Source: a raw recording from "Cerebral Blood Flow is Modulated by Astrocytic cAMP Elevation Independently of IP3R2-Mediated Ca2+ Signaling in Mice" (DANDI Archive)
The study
The authors ask whether a rise in cAMP in astrocytes, the cells that wrap brain vessels, changes vessel diameter, and whether this needs calcium release through the IP3 receptor type 2. They use bPAC, a bacterial enzyme that makes cAMP under blue light, in mouse cortical astrocytes.

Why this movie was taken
It is one of many recordings, from the comparison group for the bPAC mice. An awake 12-week-old male control received a 1 s blue-light pulse at 14.2 to 15.2 s. Metadata name an Itpr2 mouse line; whether this animal lacks the receptor is unsure. Somatosensory cortex is seen from above with a one-photon macroscope; albumin-mScarlet makes blood plasma bright. Left: fluorescence. Right: smoothed change from the first 14 s, -5% (black) to +5% (white), mid-grey for none. Bright lines along both walls mean widening, dark lines narrowing; one of each means movement. Even brightening of all vessels can come from background bleaching; dimming during the pulse is light leak. 150 frames, 0.6 s apart, each averaging 3 raw frames, 0 to 89.4 s. Small sideways shifts were corrected and broad brightness changes divided out. Scale not recorded.

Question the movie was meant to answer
Does blue light alone, in a control mouse, alter the diameter of cortical surface vessels, and if so when and where?

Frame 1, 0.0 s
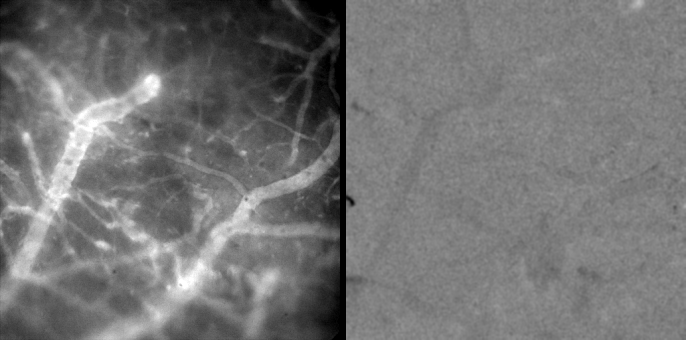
The blood vessels on the surface of this awake mouse's somatosensory cortex are at rest, before any blue light. Albumin-mScarlet circulates in the plasma, so it marks the lumen rather than the wall. The left trunk is broad and bright and gathers many fine vessels along its length, which suggests a vein. The right trunk is smoother, with few branches, and is more probably an artery with a thin arteriole and a side branch, but flow direction and wall muscle are not visible. The left trunk's blunt, bright end is probably where it rises from the cortex.

In arterioles, smooth muscle sets diameter: calcium drives contraction, while cAMP and nitric oxide favour relaxation. Astrocyte endfeet cover the vessels within the tissue and can release vasoactive signals, partly through calcium freed by IP3 receptor type 2. The bPAC mice test whether astrocyte cAMP engages this control. This control asks whether light alone does, since blue light might warm tissue, relax smooth muscle directly, as reported in naive mice (PMC5290324), or reach the eyes of an awake animal.

Vessel calibre now sits close to its 14 s average: the change map is nearly flat. The left trunk is faintly dim along its length, and one wall of the right trunk's upper limb carries a thin dark line. Without a matching line on the opposite wall, that is weak evidence of narrowing, and may reflect resting fluctuation or slight movement.

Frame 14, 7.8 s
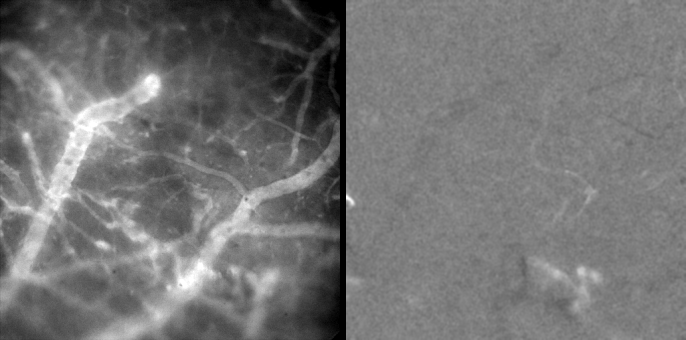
The vessels hold their resting calibre, and no blue light has yet reached them; the right trunk and its branches wander within about 1.5% of their mean. The vascular bed beside the lower right trunk does fluctuate: it dims between 2.4 and 6.6 s, then brightens by 7.2 to 7.8 s. At 2.4 and 5.4 s dim and bright patches lie side by side, as expected if the awake brain shifts or tilts slightly, probably with breathing or body movement, leaving local displacement that the sideways correction cannot remove. Smooth muscle usually changes vessel diameter over about a second or longer, so a sign reversal within 0.6 s fits motion better than dilation.

Where the thin arteriole leaves the right trunk, fine bright lines appear at 7.8 s, mostly without a partner on the opposite wall; the same region was dark at 3.6 s. This alternation supports the earlier reading of the trunk's one-sided line as fluctuation or movement. The left trunk's dimness comes and goes, so it shows no sustained narrowing. Any light response must exceed this baseline and persist.

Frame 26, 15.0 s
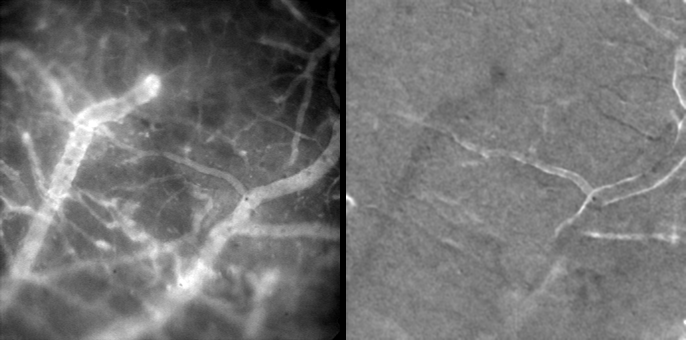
The arterial tree is widening, with the blue light on for about 0.8 s. The thin arteriole is already about 15 to 20% wider than at rest, and the right trunk and its side branch about 5 to 11%, against resting wander of about 1%. Both walls of the arteriole and of the trunk's upper limb carry bright lines; the side branch and lower trunk show one wall more clearly. Light leak should dim vessels, as it does along the left trunk, so it does not explain the paired lines. The left trunk itself changes by no more than about 1%, so relaxing smooth muscle in an artery, and little change in a vein, is the likeliest reading.

The arteriole seems to lead: it is slightly wider at 14.4 s, before the trunk changes, and has covered about four fifths of its widening by 15.0 s, the trunk about half. In awake mice, sensory dilation spreads backward from arterioles to upstream pial arteries (PMC7481125), which this would fit, although so thin a vessel is hard to measure.

The right trunk's opposite-signed walls at 13.8 s mean displacement, but no larger than at rest, so they do not establish a movement before the light. A very slight brain shift begins with the dilation, as if the mouse startled. Blue light can also relax arteriolar smooth muscle directly in other work (PMC5290324). Persistence after the pulse will test the dilation reading.

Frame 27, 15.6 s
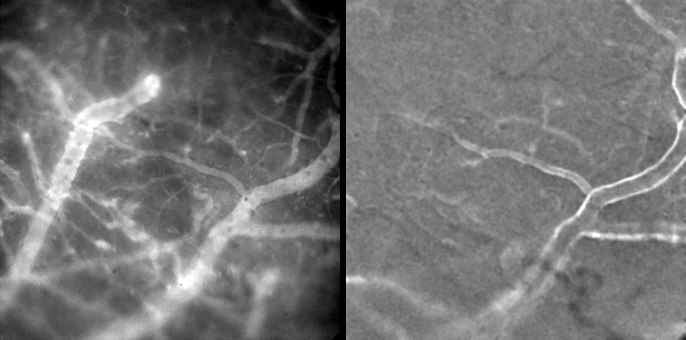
The arterial tree reaches its widest about 0.4 s after the light went off. The right trunk is about 12 to 20% wider than at rest, the side branch about 16 to 19% and the thin arteriole about 19 to 24%. Plasma marker has filled in along both walls of the upper limb and lower trunk, and of an arterial stretch at the edge of the view beyond the upper limb. The side branch shows one strong and one faint line because it has also shifted slightly while widening. A fine, winding vessel near the junction brightens too, so extra plasma has probably entered smaller vessels. The left trunk's dimness has gone, as expected if it was light leak, and its calibre is within about 1% of rest, which supports its reading as a vein.

Smooth muscle is relaxing along the whole connected arterial tree within about a second. The lower trunk was already widening at 15.0 s to about the same fraction as the upper limb, so its clearer lines now do not show a later arrival; its blurred edges probably hid the start. This control presumably lacks bPAC, so bPAC-made cAMP is an unlikely cause. Light itself is a serious candidate: in naive, anaesthetised mice a 0.1 s blue pulse lowered smooth muscle calcium and widened arterioles by about 14%, and blue light trains left surface veins unaffected (PMC5290324). Arousal from seeing the flash remains possible.

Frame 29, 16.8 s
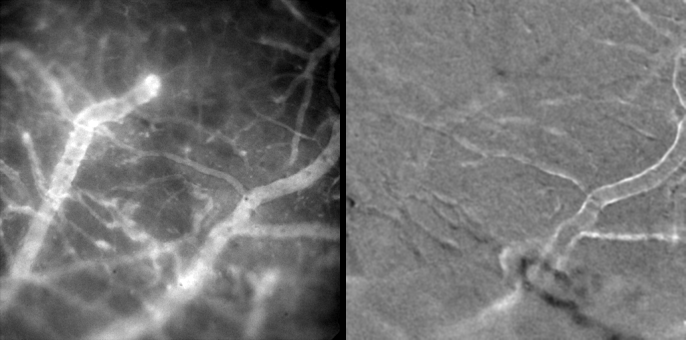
The arterial tree remains clearly wider than at rest 1.6 s after the light ended, but its dilation is already receding. At 16.2 s the trunk and side branch were still near their peak of about 13 to 20%; by 16.8 s all parts of the tree are only about 7 to 14% wider, and the lines along the trunk's walls are thinner and fainter. The thin arteriole fell first, as it rose first. Smooth muscle is regaining tone after a brief relaxation.

Tissue displacement is present but does not account for this. Dark curved bands beside bright ones appear around the lower trunk at 16.2 s and persist, while small vessels near the left trunk show light-dark edges, so vessels there have probably shifted or tilted, perhaps because the mouse moved. The side branch has moved sideways by about 7% of its own width, which hides one wall's line, yet it is still about 10% wider; the arteriole likewise keeps one clear line while remaining about 8 to 13% wider. The dilation outlasts the pulse, so leak cannot explain it. The left trunk shows no clear widening.

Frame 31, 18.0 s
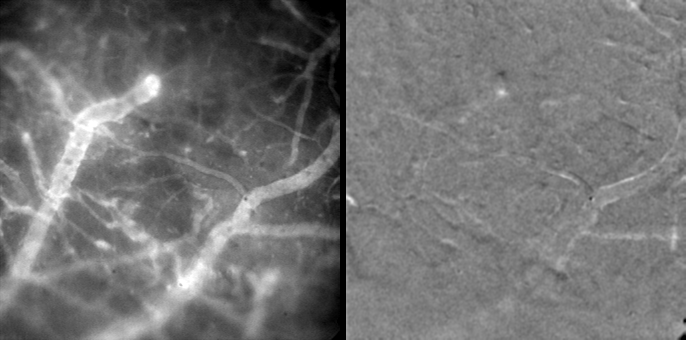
The arterial tree is returning to its resting calibre about 2.8 s after the light ended. The trunk and its branches are about 7 to 8% wider at 17.4 s and about 3% wider by 18.0 s. The right trunk's upper limb still has marker along both walls at 17.4 s, but by 18.0 s one wall is faint and the lower trunk has lost most of its paired signal; the side branch's line also fades. The thin arteriole now has a bright wall beside a dark one near the junction, so a small displacement is added to what little widening remains.

The disturbance around the lower trunk is much weaker by 17.4 s, while the trunk is still wide. All parts of the tree narrow together whether or not the tissue beside them moves, which fits real dilation better than motion or focus change. Smooth muscle is probably contracting again as calcium and myosin phosphorylation recover. A rise and fall within roughly 3 s fits a brief drive, either light on the muscle or arousal; bPAC signals in other cells last longer, with a half-decay of about 10 s after a 50 ms flash in neurons (PMC8522238). The left, vein-like trunk still shows no widening, only a small shift near its blunt end.

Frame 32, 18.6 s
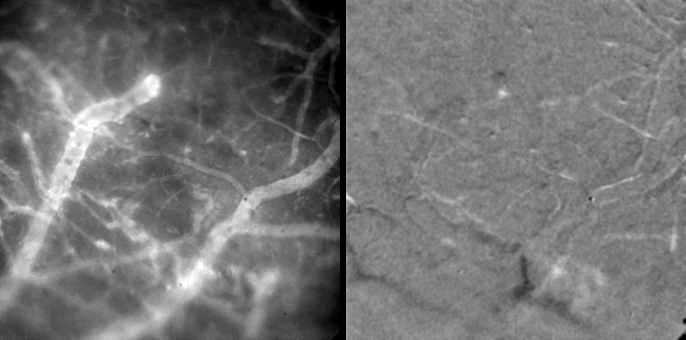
The brain surface has probably shifted or tilted again, while the right arterial tree stays about 3% wider than at rest. Within 0.6 s, the vascular bed beside the lower trunk has become dark on one side and bright on the other, and small vessels toward the left trunk have regained light-dark edges. Similar patterns appeared before the pulse, so this needs no light response. Smooth muscle would be unlikely to produce such abrupt, opposite changes in neighbouring vessels; breathing or body movement is likelier.

The trunk's upper limb keeps a bright line on one wall and only a faint partner, the remnant of the dilation. The thin arteriole's dark wall has vanished, supporting displacement there, and the side branch remains only faintly bright. Fine vessels beyond the upper limb brighten too, but they are too thin to separate dilation from a focus change.

The disturbance returned at full strength without widening the trunk again. Movement of this kind therefore does not by itself produce the strong paired lines seen after the light, which supports that dilation as real.

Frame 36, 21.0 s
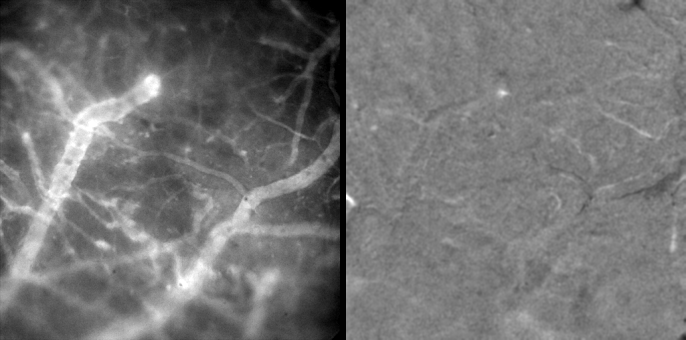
The arterial tree has completed its return to resting calibre by about 5 to 6 s after the light ended. A residual widening of about 3% lingers to 19.8 s, largest in the thin arteriole, falls below 1% at 20.4 s, and by 21.0 s the tree is about 1% narrower than before the pulse, within its resting wander. The short paired lines on the arteriole near the junction at 19.2 s belong to this tail.

Tissue movement accounts for most of the rest. The disturbance beside the lower trunk strengthens at 19.2 and 19.8 s, collapses by 20.4 s and is almost gone by 21.0 s. Such a burst and release fits a body movement or postural shift better than slow changes in smooth muscle tone. At 21.0 s the right trunk's upper limb and the thin arteriole each brighten on the side facing the left trunk and darken on the other, so both have probably shifted toward it.

Sustained dilation, as expected from long-lasting cAMP, is absent. The left trunk shows no lasting widening.

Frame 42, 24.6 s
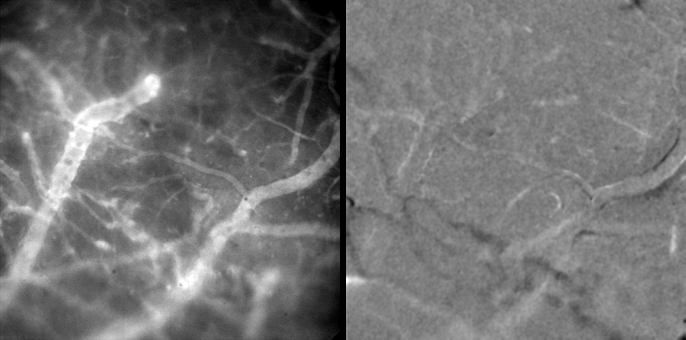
The brain surface has probably moved into a new, slightly tilted position, while the arterial tree sits at or just below its resting calibre about 9 s after the light ended. From 21.6 to 24.0 s the trunk and its branches are about 1 to 2% narrower than before the pulse, which could be a faint rebound of tone after the dilation, though it barely exceeds resting wander. By 24.6 s they are back within 1% of rest.

From 22.2 s, the small connected vessels between the two trunks stay dim. Their dimming together suggests displacement or focus change, although a passive loss of venous blood volume cannot be excluded. A bright margin beyond the left trunk comes and goes between neighbouring frames, as movement would produce. The right trunk's upper limb switches abruptly by 24.6 s: its far wall, dark at 24.0 s, turns bright and marker rises across its breadth, with a dark stretch along the opposite wall farther out. Opposite signs with almost unchanged width mean the limb has moved rather than relaxed.

The left, vein-like trunk carries short, weak lines near both walls and measures only 1 to 2% wider. Slight venous distension would fit, but so would defocus. Neither trunk shows a convincing delayed response to light.

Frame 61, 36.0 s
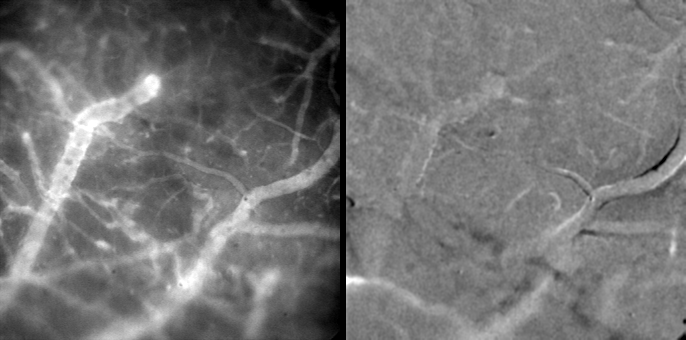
The arterial tree shows no second dilation and is instead slightly narrower than at rest for several seconds. From 26.4 to 33.0 s the trunk, side branch and, less steadily, the thin arteriole run about 1.5 to 3.5% below their pre-light calibre, then recover to within 1% by 36.0 s. Smooth muscle tone has probably risen a little, either as a mild undershoot after the light response or as a spontaneous fluctuation.

The vessels also change position slowly. The upper limb's marker lines weaken by 28.2 s, then strengthen toward 36.0 s with opposite signs: the wall facing the left trunk is dark farther out, while the opposite wall is bright. The thin arteriole becomes a bright-dark pair from 32.4 s, and the side branch keeps a dark wall beside a brighter lumen. Muscle relaxation should move both walls outward, so drift, tilt or slight bending explains these pairs.

Small vessels between the trunks recover by 34.2 s, then dim again, while a blurred vessel below them turns from dark to bright, which suggests shifting depth. The left trunk brightens almost evenly and measures about 1% wider; background loss, focus or slight venous filling could each do this. About 21 s after the light, lasting dilation is not evident.

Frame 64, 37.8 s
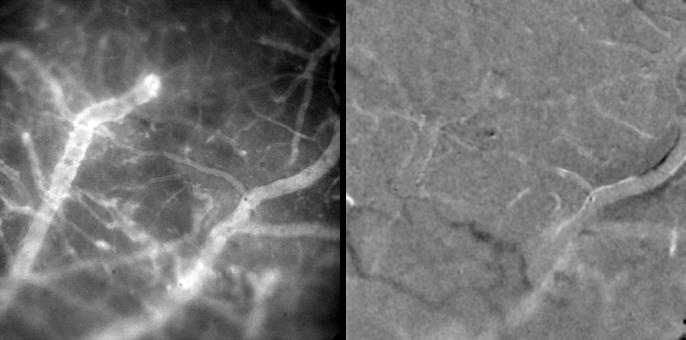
The arterial tree makes a small, brief widening about 22 s after the light, while the cortical surface is probably relaxing back from its displaced position. At 37.2 and 37.8 s the trunk near the junction, the lower trunk, the side branch and the thin arteriole widen together, by about 3.5 to 4% on average against resting wander of about 1%, while the left trunk does not change. A shared change confined to the arterial tree suggests smooth muscle easing slightly. It is about a quarter of the response to the pulse and comes late, so a spontaneous fluctuation, perhaps with movement or arousal, is likelier than a delayed light effect.

The thin arteriole loses its dark wall by 36.6 s and keeps one bright wall. The side branch's dark wall fades by 37.2 s, and the opposite-signed pair on the right trunk's upper limb shortens, so position is changing too.

The blurred band near the base of the left trunk stays bright to 37.2 s, then within 0.6 s gives way to a thin dark edge, too abrupt for a change in venous filling. Small vessels between the trunks stay dim, now along a sharper contour, suggesting altered depth or position. The left trunk's even brightening fades within 2 s, as bleaching could not do.

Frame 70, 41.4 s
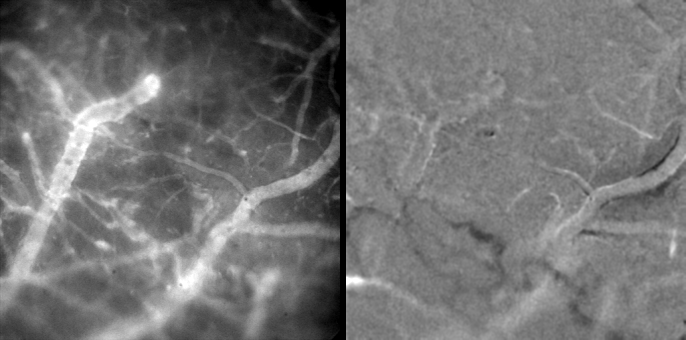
The right arterial tree loses its small widening and is probably bending or rotating slightly, about 26 s after the light. The average widening falls from about 2% at 38.4 s to none at 41.4 s, too brief and small to be a sustained loss of tone. Near the arteriole junction, the trunk's wall facing the left trunk is bright and the opposite wall darkens from about 39.6 s. Farther out the signs reverse, so the two stretches have moved in opposite directions. Smooth muscle relaxation should brighten both walls, and contraction darken both. The thin arteriole and side branch regain dark walls near the junction, so the return toward the earlier position did not last.

Beside the lower trunk, bright and dark patches appear at 38.4 s, fade by 40.2 s, and give way to a new dark band at 41.4 s. The blurred vessel at the left trunk's base brightens again. Both fit repeated small body movements.

The left trunk's faint wall lines persist, though unevenly, and it measures only about 1% wider than before the pulse. A slight passive distension is possible, but a focus change could also produce this, and a link to light is not shown.

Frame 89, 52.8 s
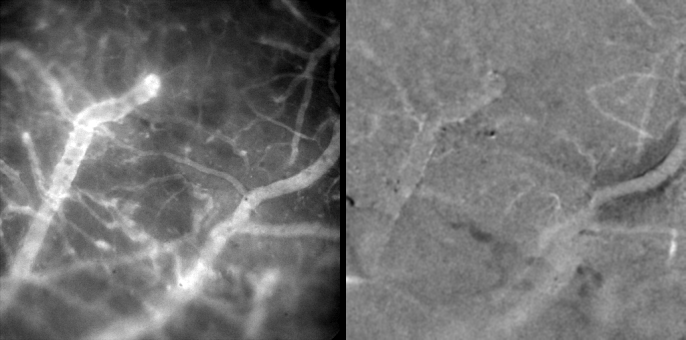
The right arterial tree is probably settling out of its bent position, with no delayed dilation about 38 s after the light. The thin arteriole's bright-dark pair fades between 43.2 and 49.2 s, the side branch's dark wall shortens to a stub near the trunk, and the line along the upper limb's wall facing the left trunk thins by 52.8 s. This gradual fading over several seconds fits tissue relaxing after a shift.

The upper limb now brightens across its lumen, while tissue on both flanks dims. Dilation would brighten the walls instead, and the tree's calibre stays within about 2% of rest, so neither dilation nor constriction explains it. Sharper focus or loss of background fluorescence is likelier.

The left trunk's wall lines have largely merged into similar even brightening and its calibre has drifted back to its pre-light value, so venous distension is poorly supported. A fine branch near the junction brightens to 51.0 s, then fades, too briefly and locally to suggest a light response.

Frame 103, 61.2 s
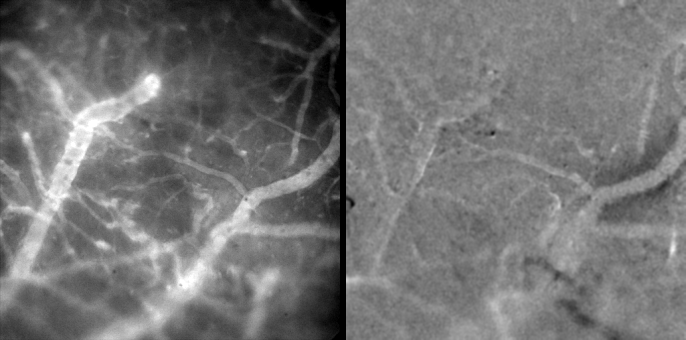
The right arterial tree still shows no delayed dilation 46 s after the light, and small movements keep interrupting its return to rest. At 55.8 s the thin arteriole and the trunk near the junction brighten along one edge, while the upper limb keeps a dark line on its far wall. By 58.2 s these one-sided signals have largely gone, too fast and unpaired for a change in muscle tone.

A dark band crosses the lower trunk from 54.0 to 58.2 s, is absent at 60.0 s and returns by 61.2 s. Because it cuts across the vessel, tilt or a focus shift is likelier than constriction.

The upper limb, side branch and, by 61.2 s, the arteriole are brighter across their width, and the tissue flanking the limb stays dim. Sharper focus or background loss fits best, though the arteriole is too thin to exclude slight dilation. The left trunk has one clear bright wall, which does not establish venous distension.

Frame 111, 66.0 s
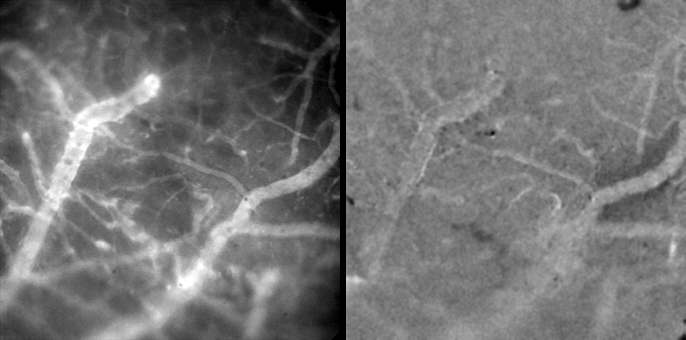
The arterial tree still shows no lasting delayed dilation, about 51 s after the light, and the brain surface has probably shifted or changed depth again. The dark looped band over the lower trunk holds from 61.2 to 64.2 s and is largely gone by 65.4 s. The blurred vessel at the left trunk's base brightens at 63.0 s and fades as the band clears, so one posture held and released could explain both. Because the band does not follow the vessel's walls, I still doubt constriction, although something in the optical path could also produce it.

The thin arteriole brightens and measures about 7 to 8% wider at 64.2 to 64.8 s, with only about 2 to 3% across the tree, then falls back by 65.4 s. This barely exceeds resting wander, so at most smooth muscle fluctuated briefly. Fine vessels near the junction and beyond the upper limb sharpen at 66.0 s, as a focus change would produce. The upper limb and side branch stay evenly bright, without paired wall lines. The left trunk keeps one bright wall, so venous distension remains unsupported.

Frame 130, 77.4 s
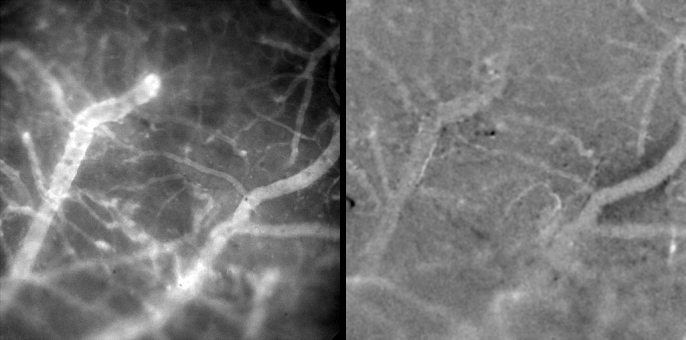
The arterial tree widens briefly and slightly at about 70 s, then returns to rest; no lasting dilation follows the light, now 62 s past. The average widening grows from 2% at 68.4 s to about 5 to 6% at 70.2 s, largest in the thin arteriole at about 10%, and is gone by 72.0 s, while the left trunk changes little. A shared rise confined to the arterial tree suggests a short easing of smooth muscle tone, probably spontaneous or linked to movement or arousal.

Small movements continue around it. At 67.8 s the right trunk's wall facing the left trunk darkens just below the arteriole junction, and the arteriole becomes a bright-dark pair; both signs vanish by 69.6 s, return at 72.0 s, then weaken. The upper limb stays bright across its lumen between dim flanks, a pattern that barely changes during the movements, so gradual loss of background fluorescence seems likelier than sharper focus.

A fine, winding vessel near the junction fills with marker from 70.8 to about 74.4 s, just after the arterial widening, and fades by 75.6 s. Fewer red cells would leave more labelled plasma inside, so a brief change in capillary flow is possible, perhaps driven by the artery; a focus change cannot be excluded. The left trunk keeps one bright wall, without convincing venous distension.

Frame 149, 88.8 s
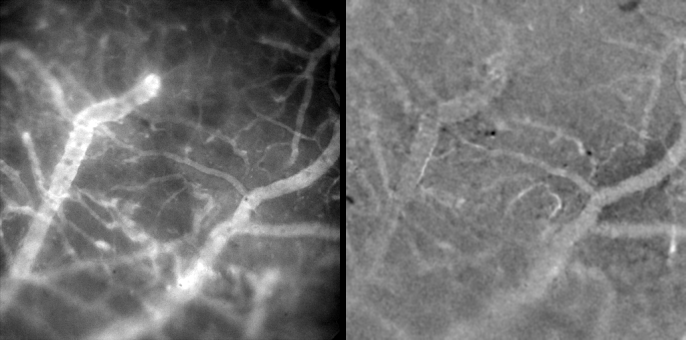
The arterial tree nears the end of the recording without a lasting delayed dilation, about 74 s after the light, while flow in one fine vessel probably fluctuates. The fine vessel near the arteriole junction fills with plasma marker on its junction side at 87.0 s; by 87.6 s the bright stretch has moved toward the left trunk, and a small dark spot sits in or beside the vessel on the junction side, staying to 88.8 s. A slug of plasma poor in red cells, travelling from the arterial side toward the vein ahead of a cell that lodged briefly, would give this order. A focus change is less likely, because neighbouring fine vessels barely change and a similar dark band over the lower trunk at 79.2 s brought no such filling.

That band returns at 87.0 s and clears again, and the trunk's one-sided dark wall below the junction is gone by 88.8 s, as displacement would allow. The tree widens by only about 4% at 79.8 s, for one frame. The thin arteriole then stays brighter and perhaps 5% wider on average, but background loss can mimic so small a change in so thin a vessel.

The only large arterial dilation remains the one that began with the light and ended by about 20 s.

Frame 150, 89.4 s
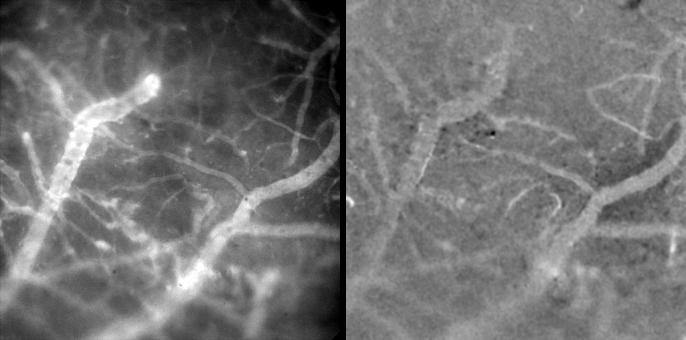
Flow in the finest vessels is probably still fluctuating as the recording ends, about 74 s after the light, while the arterial tree stays near its resting calibre. Beside the arteriole junction, the small dark spot disappears within 0.6 s, the bright stretch of fine vessel next to it fades, and marker rises again farther along, toward the left trunk. This supports the earlier idea of a briefly lodged cell: once it moved on, the plasma-rich stretch just beyond it could be carried away and replaced by red cells. The cell itself cannot be identified.

Beyond the right trunk's upper limb, thin looping branches fill with plasma marker along their length, while winding vessels nearer the junction dim. Opposite changes in neighbours fit shifting red cell content better than one uniform focus change, although tilt could contribute: the trunk's dark wall below the junction returns and its lower end brightens in patches.

The tree as a whole is within about 2% of rest, and the upper limb and side branch show no paired wall lines, so a delayed arterial dilation remains unsupported.

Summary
Pial arteries set their calibre through smooth muscle tone, while veins follow passively. Albumin-mScarlet marks the lumen, so widening shows as plasma marker along both walls. Until 13.8 s the right, arterial tree wandered within about 2% of its mean. At 15.0 s, during the light, its thin arteriole was already about 15 to 20% wider and the trunk about 5 to 11%. At 15.6 to 16.2 s the trunk and side branch were about 12 to 20% wider and the arteriole up to 24%. The tree was about 7 to 14% wider at 16.8 s, 3% at 18.0 to 19.8 s, and at rest by 20.4 to 21.0 s. The left, vein-like trunk stayed within about 1 to 2% throughout. This fits brief smooth muscle relaxation along one arterial tree, an identity inferred from its shape and behaviour. The tree then ran about 1.5 to 3.5% below rest from 26.4 to 33.0 s. Small shared widenings of about 4% at 37.2 to 37.8 s and 5 to 6% at 70.2 s were probably spontaneous. Repeated shifts and tilting gave opposite-signed walls, as at 36.0 s. From 52.8 s lumens brightened evenly against dim flanks, probably because background fluorescence was lost. A fine vessel filled with marker during the dilation, from 70.8 to 74.4 s and at 87.0 s, which fits changing red cell content.

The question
In this recording, yes: a brief arterial dilation accompanied the blue light, beginning at 14.4 to 15.0 s, peaking at 15.6 to 16.2 s and mostly over by 18.0 s. It occurred in the right trunk and its branches, not in the left, vein-like trunk. It outlasted the pulse, so light leak cannot explain it, and it far exceeded what tissue shifts or later fluctuations produced. No sustained or large delayed dilation followed to 89.4 s. It is unlikely to be chance: a second recording with the same mouse id and one from another control widened by about 12 and 15% at the same moment, while a third control gave a weaker, slower rise. The timing therefore points to the pulse, but not to the route. Blue light relaxes arteriolar smooth muscle directly in naive mice, sparing veins (PMC5290324); seeing the flash, arousal or a startle could also dilate arteries, and a very slight brain shift began with the response. Shielded-eye, sham-light and lower-power trials, with body and pupil recording, would separate these. Any early dilation in bPAC mice must be compared with this one.

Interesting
First, the thin arteriole seemed to lead: it had covered about four fifths of its widening at 15.0 s, when the trunk had covered about half. Dilation starting in small vessels and spreading back to the trunk is known for sensory stimulation in awake mice (PMC7481125). I am confident of the widening and only moderately of the order, because the arteriole is thin and frames are 0.6 s apart. Faster imaging of wall-to-wall diameter would test it.

Second, in a fine vessel near the arteriole junction a bright stretch moved toward the left trunk between 87.0 and 87.6 s, with a small dark spot behind it that vanished by 89.4 s. A cell may have lodged briefly, with a plasma-rich stretch beyond it. My confidence is low to moderate; two-photon line scans with labelled leukocytes would test it.

Third, the arterial segments also shared small fluctuations of a few percent late in the recording, mostly not followed by the vein, and dipped slightly below rest after the response. This could be spontaneous vasomotion and a mild undershoot. I am fairly sure the changes are shared and unsure of their cause; repeated trials aligned to the light and to body movement would show which belong to the response.

